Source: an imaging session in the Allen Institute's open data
# Strong, fast gratings turn down most inhibitory neurons in a resting mouse's visual cortex

A strong moving pattern is expected to recruit inhibition in visual cortex: more input brings more excitation, and more inhibition arrives to hold it in check. In the upper layers of this mouse's primary visual cortex, most of the imaged inhibitory neurons did the reverse. They were most active in front of a plain grey screen or very faint stripes, and stronger drifting stripes turned them down. High-contrast stripes suppressed five to seven cells in ten, depending on the measure, and the fastest stripes seven to nine.

When fast stripes vanished, the cells sprang back at once. After strong, slow stripes they dipped further, rang for a few cycles at about 6 Hz, and stayed low. The mouse sat almost still for the whole hour, and that may be central to both results.

## The circuit and the experiment

Cortical inhibitory neurons fall into a few families. Parvalbumin (PV) cells inhibit the cell bodies of excitatory neurons, and somatostatin (SST) cells inhibit their dendrites. VIP cells mainly inhibit SST cells and are inhibited by them in return. Lamp5 and Sncg cells are further families common near the surface. This mouse made the calcium indicator jGCaMP8s in inhibitory neurons generally, so the families were seen together but could not be told apart. Every family name attached to a cell below is a guess.

The animal was a six-month-old female, head-fixed on a wheel, with no task to perform. Two-photon imaging covered eight planes, each 400 µm wide and 40 to 320 µm deep, about 11 times a second. They held 379 cell bodies, not counting likely duplicates.

Gratings drifted in one of eight directions for two seconds, with one second of grey between them. In a contrast series they drifted at 1 Hz (cycles per second) and ranged from 5% to 80% contrast. In a speed series they had 80% contrast and ranged from 1 to 15 Hz. Both series ran twice, always in that order, with six minutes of grey in the middle. There were 1,094 gratings and 26 blank trials on which none appeared. The logged stimulus times ran 20 seconds early; times here follow the responses and may be off by some tens of milliseconds. Which grating was which is inferred from the order of the stimulus codes and from the responses; the compass directions are the least certain.

Activity is given in points. One point is a 1% change in a cell's fluorescence (% ΔF/F in the figures). Zero is the cell's baseline for the session and does not mean silence.

## Contrast and speed both turn inhibitory cells down

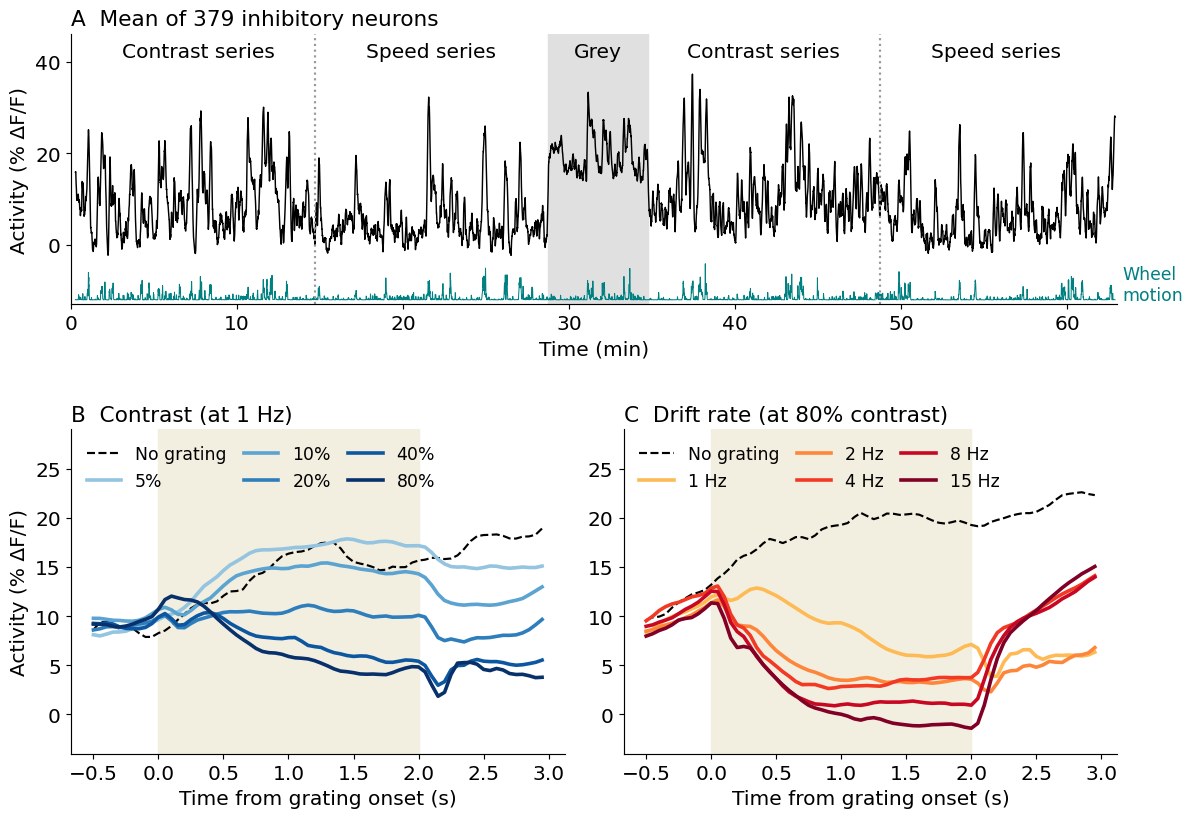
The average cell stood at 17 points on blank trials: 15 in the contrast series and 19 in the speed series. As contrast doubled step by step from 5% to 80%, it went from 17.0 to 14.7, 10.4, 6.8 and 5.5 points (panel B). Activity fell with contrast in 333 cells (88%) and rose in only 21. Speed pushed the population lower still, from 8.0 points at 1 Hz to zero at 15 Hz (panel C). Compared with all blank trials, the 80% grating of the contrast series suppressed 272 cells (72%), and the 15 Hz grating suppressed 337 (89%). Against each series' own few blanks, the shares were 56% and 85%. Suppression dominated at every depth.

The cells were not merely being shown the wrong direction. At 80% contrast, three quarters stayed below their blank level even for their best direction, chosen on separate trials. Nor was the mouse freezing at strong stimuli: its movements did not differ across gratings, and 343 cells declined with contrast on still trials alone. The surrounding mesh of inhibitory axons and dendrites, the neuropil, dimmed as well and could have contaminated the cell bodies. Subtracting it in full lowered the shares from 72% and 89% to 53% and 67%. The exact share is therefore uncertain, but on every measure at least seven cells in ten averaged below their blank level.

Other work makes part of this familiar. Millman and colleagues (eLife, 2020) found that VIP cells are suppressed by high-contrast gratings, whereas SST cells are driven by them. But VIP cells are a minority of inhibitory neurons and are unlikely to account for so many cells. Bugeon and colleagues (Nature, 2022), using brief grating patches, found that responsive Sncg cells were almost all suppressed, Lamp5 and VIP cells were mixed, and PV and SST cells were almost all excited. The balance here lies much further towards suppression.

One likely explanation is that a sustained grating, presumed here to fill the screen, lowers local excitatory firing in a resting animal. Mouse cortex behaves as an inhibition-stabilised network (Sanzeni and colleagues, eLife, 2020), in which inhibitory cells depend heavily on their excitatory neighbours and the two can fall together. Excitatory cells were invisible here, so this remains an interpretation.

## The faintest grating splits the population

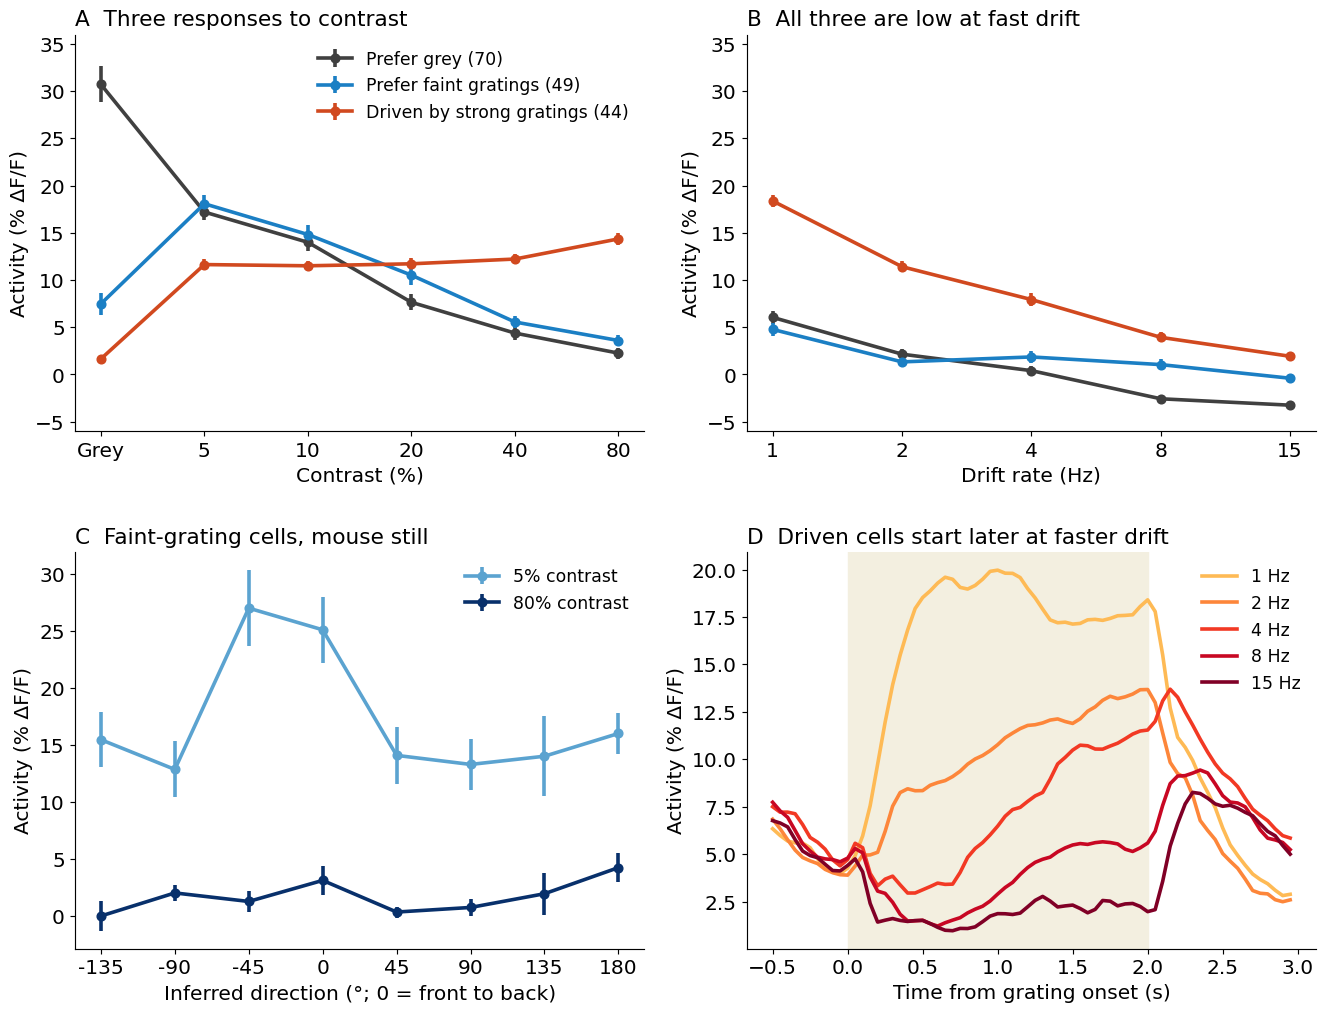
At 5% contrast the population average was close to its blank level, as though nothing had been seen. In fact cells were moving in opposite directions (panel A). Seventy fell, from 31 points to 17. They made up 30% of the cells at 232 and 278 µm and 14% elsewhere. Eighty-four rose. Of these, 49 were not driven by strong gratings: they climbed from 7 points on blanks to 18 at 5% contrast, then sank to 4 at 80%.

Cells sorted this way in one half of the session behaved the same way in the other. The counts are soft, however, because blanks were few. Against the 13 blanks of the contrast series alone, only 10 falling and 38 rising cells could be confirmed, and falling cells picked on separate trials dropped less, from 25 points to 18.

The 49 faint-grating cells shared a direction preference at 5% contrast (panel C). With the mouse still, they reached 25 to 27 points for what is probably front-to-back motion and one adjacent direction, against 13 to 16 for the other six. At 10% contrast, the opposite direction worked just as well. The bias resembles the one Millman and colleagues described in VIP cells, which they proposed amplify weak signals by inhibiting SST cells. In that study the response was weak in stationary mice. Here it was plain without any running. The cells that fell even at 5% contrast fit that description less well and may be another type.

## A small driven group prefers slow motion

Only 44 cells (12%) were excited by strong 1 Hz gratings, averaged over directions. About half brightened outright, and the rest rose only relative to the dimming neuropil. The group was quiet on grey. Twelve lay in the plane at 66 µm, where they formed a third of the cells, against 9% in the other planes.

Their nearly flat average contrast curve hides a range of behaviour. The quicker half peaked within about half a second. That early burst was three times larger at 80% contrast than at 5%, but their later activity was the same at both. The slower half kept climbing for the full two seconds, and their response nearly doubled across that contrast range. The slow cells resemble SST cells, whose excitatory synapses are known to strengthen during sustained firing, although SST cells in Millman's study needed high contrast. They are plausible suppressors of the faint-grating cells.

Speed delayed the driven group and then defeated it (panels B and D). Its response reached half height after 0.3 seconds at 1 Hz, 0.7 seconds at 2 Hz and 1.3 seconds at 4 Hz. At 15 Hz the group stayed at its blank level. Thirteen cells in the whole sample seemed excited at 15 Hz, but only one brightened outright.

This counts against the simplest circuit, in which the driven cells silence everyone else. Suppression was deepest just when those cells were least active. Fast gratings probably act another way, either by withdrawing excitation or through inhibitory cells that were not seen.

Responses also reflected recent history. The same 80%, 1 Hz grating appeared in both series, yet it lifted the driven cells 16.5 points above blank in the speed series and 12.7 in the contrast series. The difference had the same sign in 37 of the 44 cells and appeared in both halves of the session. It was smaller, 18% rather than 30%, when measured from the moment before each grating. It did not depend detectably on the preceding grating and seemed to build over minutes. Slow adaptation to 1 Hz motion, which filled the contrast series but only a fifth of the speed series, could explain it. Three quarters of the other cells shifted the same way, so the change may be circuit-wide.

## Fast gratings end in a rebound, slow ones in ringing

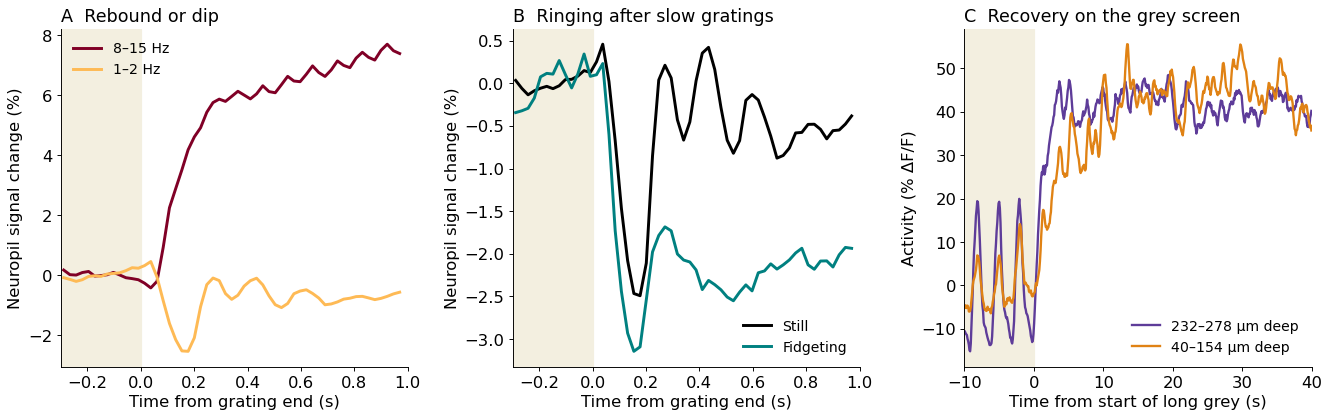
When an 8 or 15 Hz grating disappeared, 306 cells were already rising within 0.2 seconds. After 15 Hz the population regained 14 points in under a second. When a strong 1 Hz grating disappeared, 206 cells dropped further and only six rose in that same early moment. The trough came about 0.17 seconds after the stimulus ended, and by the end of the gap the population had made no net recovery. The neuropil showed the same two patterns (panel A); subtracting it in full left about 200 cells rebounding and 70 dipping. A dip also followed faint gratings, which barely suppressed the population, so it probably marks the loss of visual drive.

The switch lay between 2 and 4 Hz. These two speeds left the population equally low, at 3.4 and 3.7 points. Less than a second later it stood at 5.7 after the slower grating and 12.4 after the faster. Depth of suppression alone therefore does not set the rebound.

After the dip, the circuit rang. The average neuropil signal peaked at 0.27, 0.43 and 0.62 seconds, a rhythm of about 6 Hz, resolved thanks to staggered scan times. It averaged only 0.3% of the recorded signal, most of which is a fixed background. Yet it appeared in both halves of the session, in all eight planes and in the cell bodies. It followed 1 and 2 Hz gratings at much the same frequency, so it was no echo of the stripes. It was essentially absent after the two faintest contrasts and after drift of 4 Hz or more.

The ringing depended on the animal's state (panel B). Its average was nearly four times larger on 207 still trials than on 72 trials with fidgeting, although the first dip survived movement. On single trials, movement roughly halved it.

The rhythm was not confined to endings. In the still mouse, bursts near 5 Hz came and went during strong gratings of 1 to 4 Hz, with three to six times the power seen on grey. The faintest and fastest gratings produced no such increase.

Visually evoked rhythms near 5 Hz are known in mouse visual cortex and grow with stimulus familiarity (Gao and colleagues, Journal of Neuroscience, 2021). This is probably a relative, though one session cannot test the role of familiarity. A reasonable guess is that slow gratings keep both excitation and a lingering inhibition engaged, leaving the cortex, or its loop with the thalamus, prone to oscillate. Removing the excitation exposes the inhibition and restarts the rhythm at a fixed moment. Fast gratings would instead hold down the drive itself, which returns as soon as they stop.

## On grey, cells return at very different speeds and stay up

High activity on grey was more than a passing rebound. During the six-minute pause the population averaged 19.5 points, against 8.2 during the grating series, and every minute of the pause lay between 17 and 22. For 220 cells (58%), the pause was more active than any equally long stretch of gratings. For 52 it was quieter than any such stretch. The wheel moved about 12% of the time in both conditions, and activity fell again within seconds when gratings resumed.

Among the 141 cells with the clearest step upward, the time to cover about two thirds of the rise ranged from 0.5 to 11 seconds, leaving out the extreme tenths. Cells at 232 and 278 µm typically took about one second, and cells at 40 to 154 µm took three to five (panel C above). The trend with depth was imperfect, since eight cells in the deepest plane took 2.8 seconds.

That transition happened only once, but the same cells were quick or slow in the brief gaps after fast gratings. There, the quick cells recovered 60% of the way to their grey level and the slowest only 21%. The quick cells probably track local excitation. The slow ones may be recovering from a longer-lasting inhibition, or may simply accumulate calcium more slowly. Either way, one second of grey is not a resting state for this circuit. Measured from the end of that gap, the 5% grating appeared to excite 339 cells, four times the number that exceeded their blank level.

## A fidget is worth as much as a strong stimulus

The mouse never really ran. It rocked the wheel back and forth in short bouts and never exceeded about 6 cm per second. Even so, 359 cells (95%) became more active with these movements, and only five became less active. Displacement of the brain would be expected to dim many cells as well as brighten them, so it is an unlikely explanation.

During strong 1 Hz gratings the population stood at 4 points when the mouse was still and 19 when it fidgeted. That is enough to cancel the suppression, since the still mouse on grey stood at 18. Movement did not remove the visual effect, however. In the fidgeting mouse, activity still ran from 26 points on grey down to 12 with the fastest gratings.

Arousal signals such as acetylcholine and noradrenaline, together with greater excitatory drive, are the probable cause. A more active animal might well show less suppression than this quiet one did. Pupil size was not available, so changes in arousal without movement remain unmeasured.

## A few cells with unusually specific tastes

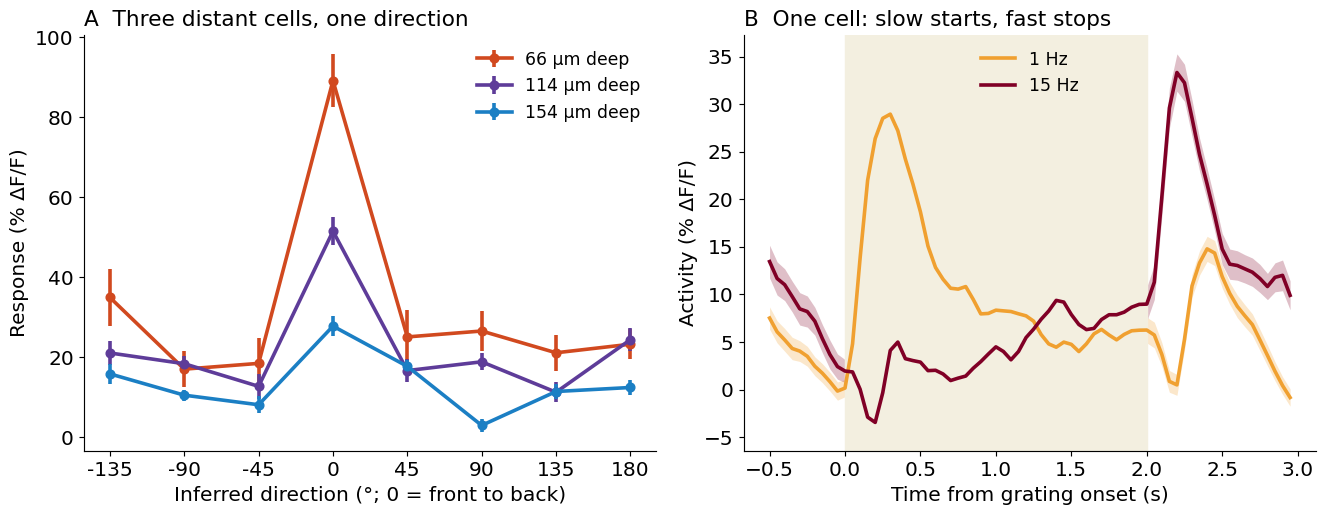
Among over a hundred cells tuned for various directions, three driven cells shared a sharp preference for the presumed front-to-back direction (panel A). The strongest rose 89 points for that direction and 24 on average for the others. The other two rose 52 against 18, and 28 against 11. Directions only 45° away were little better than the rest. The three lay at different depths and 120 to 250 µm apart sideways, so they are unlikely to be one cell seen repeatedly. Their trial-to-trial fluctuations were also linked, with correlations of 0.43 to 0.63 in the still mouse, against 0.19 for a typical pair, although up to a tenth of all pairs reached that range. They may share a direction-selective input. Eye movements provoked by that direction could also contribute.

One cell at 66 µm marked the start of slow gratings and the end of fast ones (panel B). It jumped 24 points, averaged over the burst, when a 1 Hz grating appeared, then faded. A 15 Hz grating briefly suppressed it, but it jumped 19 points when that grating vanished. It also gave a smaller, later response after slow gratings. Both large responses recurred in each half of the session. A cell that reports sudden increases in its input would behave this way, if both the arrival of a slow grating and the removal of a fast one increase excitation in the surrounding cortex. Nearly half of the driven cells also rose after 15 Hz gratings, mostly by less.

## What the session suggests

In this one resting mouse, most of the imaged inhibitory neurons were tonically active, and contrast and speed reduced that activity. Faint, slow patterns recruited one small group and slow patterns of any contrast another, while fast patterns recruited almost none. Imaging favours bright, active cells and can miss changes in fast-firing ones, so these fractions are not a census, and they do not measure the inhibition that excitatory neurons receive.

The main open question is what those excitatory neurons were doing. If they fell silent along with the inhibitory cells, fast gratings turn down the whole superficial circuit. If they fired more, the same gratings release it from inhibition. The rebound and the failure of the driven cells at high speed lean towards the first account, but do not prove it.

